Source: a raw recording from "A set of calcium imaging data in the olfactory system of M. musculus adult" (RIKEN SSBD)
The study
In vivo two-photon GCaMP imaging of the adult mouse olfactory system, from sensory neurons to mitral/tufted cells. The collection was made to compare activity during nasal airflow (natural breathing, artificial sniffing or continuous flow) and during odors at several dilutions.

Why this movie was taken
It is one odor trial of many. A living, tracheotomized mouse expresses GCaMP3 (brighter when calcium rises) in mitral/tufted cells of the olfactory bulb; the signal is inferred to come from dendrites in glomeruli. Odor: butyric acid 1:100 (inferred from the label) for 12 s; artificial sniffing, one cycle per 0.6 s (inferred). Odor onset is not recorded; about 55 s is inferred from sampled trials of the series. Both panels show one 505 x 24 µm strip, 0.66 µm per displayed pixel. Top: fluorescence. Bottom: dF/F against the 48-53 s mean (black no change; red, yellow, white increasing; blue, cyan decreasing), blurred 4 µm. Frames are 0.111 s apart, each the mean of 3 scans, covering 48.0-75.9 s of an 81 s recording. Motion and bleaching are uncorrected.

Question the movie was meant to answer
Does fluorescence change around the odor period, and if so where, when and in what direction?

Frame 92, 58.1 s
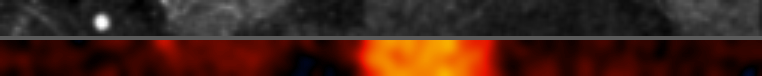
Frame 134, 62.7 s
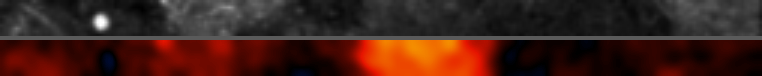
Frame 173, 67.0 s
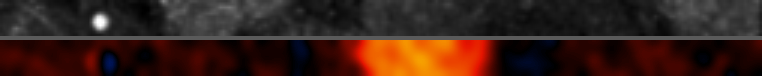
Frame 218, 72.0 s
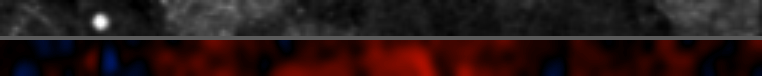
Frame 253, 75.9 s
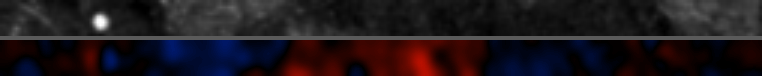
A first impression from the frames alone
Calcium signal persists after odor in one sub-glomerular band and loses its sniff rhythm. Seen: after the main fall at about 68 s the residual dF/F is not uniform. It stays strongest in one oblique band from 68.7 to 75.9 s, while most of the same glomerulus fades. Notes: it declines from about 18% to 10% over almost 8 s with little sniff modulation, and recurs in the same place in other trials. Established: GCaMP3 decay takes hundreds of milliseconds, so indicator kinetics alone cannot hold it. Inference: a subset of tufts, perhaps one cell's dendrite or an external tufted cell, may keep firing or hold calcium through a plateau, store release or recurrent dendritic glutamate. Lingering odor should still come in with each sniff and involve all tufts, so the missing rhythm and narrow shape fit it less well. A focus change repeated in each trial is a rival.

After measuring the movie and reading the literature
One strand of a glomerulus stays lit after odor
In all four trials from one mouse, a narrow strip inside one olfactory glomerulus stayed about twice as bright as its surroundings for at least 8 seconds after a 12-second smell ended, with almost none of the earlier sniff rhythm; the cause is not established.

What cannot be tested comes first: there is no calcium-insensitive channel, axial-motion record, blank-air trial or other odor for this field. The pattern is secure; its cause is not.

In 4 of 4 trials, all from one glomerulus of one mouse, a weakly visible glomerulus responds strongly to butyric acid and then falls by half in about 0.33 s throughout. The remainder is uneven. An oblique strip about 20 µm wide keeps 1.9-2.2 times the signal of its flanks, against 1.1 during odor. In main it falls from 0.28 to 0.19 between 69 and 76 s. Maps correlate 0.96-0.98 between trials. Sniff modulation drops from 27-29% of the mean to 2-7% while other regions keep their 1.66 Hz rhythm. The flanks lose most of theirs too, so the strip differs in retention, not in losing the rhythm. Its excess grows during odor and roughly doubles as the fast component falls.

The processing is unlikely to have made it. Three-scan averaging and a 4 µm blur can soften but not create a strip fixed in place, the gray panel agrees, and the baseline is flat there. The excerpt hides the end of the decay, as it stops at 75.9 s of 81 s; the 5 s baseline cannot show slow drift before odor.

Tissue or focus drift is the main technical rival. A bright spot shifts 0.5-0.8 µm in every trial, and the strip's excess follows that course (r=0.81). In-plane gradients explain at most 14% of the map; axial motion is unmeasured. In trial 6 only, the residual halves near 75 s and partly returns. I first read this as strong evidence for activity. Re-measured, it is weaker: the flanks drop too, and the spot moves 0.19 µm without returning. That movement predicts a 0.0002 drop against 0.096 seen, and areas outside the hidden and left glomeruli change no more than in controls, so an activity change is still the better account, but n=1 and it could be a pause in input to the whole glomerulus. Covariance maps gave no support in the other three trials.

I favor maintained activity in some mitral/tufted processes (about 55%). Odor retained in mucus could drive them steadily, so the reader's argument that lingering odor must be rhythmic is too strong.

The nearest paper opened, PMC4219419, reports slow rise and decay in mitral cells with 15-s odors. Mitral bursts over 100 s and timing differences between sister cells are also known. What remains is the fixed strip within one glomerulus. The source paper and two title-level precedents could not be read.

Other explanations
1. Trial-locked tissue or focus drift, including axial: about 22%. FOR: the spot shifts 0.5-0.8 µm from 56 s in 4/4 trials; excess follows it (r=0.81); in trial 6 detrended excess and spot x correlate -0.64, and main gives -0.54; the drop coincides with spot movement. AGAINST: correlations in the other two trials have the opposite sign (0.53, 0.13); the trial-6 step of 0.125 µm is only 1.6 sd of that trial's pre-odor steps; the spot does not move back when the band recovers; the measured shift predicts a 0.0002 drop against 0.096 seen; areas outside the hidden and left glomeruli change no more than in pre-odor controls (0.0085 against 0.008-0.011). In-plane gradients explain 6-14% of the residual map; between-trial baseline changes do not match the strip (r -0.19 to -0.28). The axial component is unmeasured.
2. Tonic input from butyric acid retained in mucus, with stronger readout in some processes: about 15% as sole cause. FOR: the whole glomerulus keeps an unmodulated residual; input could pause glomerulus-wide, as the trial-6 drop did. AGAINST: band/flank ratio nearly doubles relative to odor.
3. Calcium retention, buffering or nonlinear indicator: about 7%. FOR: the excess appears to jump at offset, as compression at high calcium would give. AGAINST: same-pixel half-fall 0.33 s; drop and partial return (1/4).
4. Display, averaging or baseline-division artefact: under 1%. Baseline is flat across the band (band/flank 0.99-1.01).
5. Sniffing stopped: excluded by regions that stay rhythmic.

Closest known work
Nearest opened: PMC4219419 (passages). With 15-s odors, mitral cells show slow rise and decay, some growing responses and occasional off-responses. Left as new: a fixed strip inside one glomerulus that keeps about twice its flanks' residual with little sniff rhythm.

PMC4254087 (opened, passages): rat mitral cells fire regenerative bursts over 100 s that brief odor can trigger. Same: single-cell persistence. Differs: bursts strongly entrained to respiration.

PMC6597857 (opened): sister cells of one glomerulus differ in timing; mitral responses outlast sensory input. Differs: single inhalations.

PMC8059884 (opened): glutamate onto mitral/tufted dendrites can return slowly after odor. Differs: no within-glomerulus strip in the passages read.

PMC5890244 (opened, passages): diverse sister cells, first sniff only. PMC3610170 (opened, passages): apparent offset responses follow sniff bursts.

Not opened: PMC3761593 (odor 'afterimage'; unavailable) and Matsumoto 2009 ('Odor-induced persistent discharge of mitral cells'; title only). Either may be a closer precedent.

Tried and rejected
Baseline division: rejected. In-plane motion as main cause: rejected; axial motion not testable. Duplicate frames, clipping: none of note. Sniffing stopping: rejected. Sniff phase to identify cells: uninformative, 4-9 ms lead with 111 ms frames. Slow covariance as proof of ongoing activity: failed in 3 of 4. My own first statement that the reference spot did not step during the trial-6 drop was wrong and is withdrawn: it moved 0.19 µm. The minimum of 0.08 quoted then was a single frame; the window mean is 0.111. A spot at columns 95-102 rises slowly after offset in all trials; beside a glomerular edge, not interpreted, and a sign that other slow changes occur.

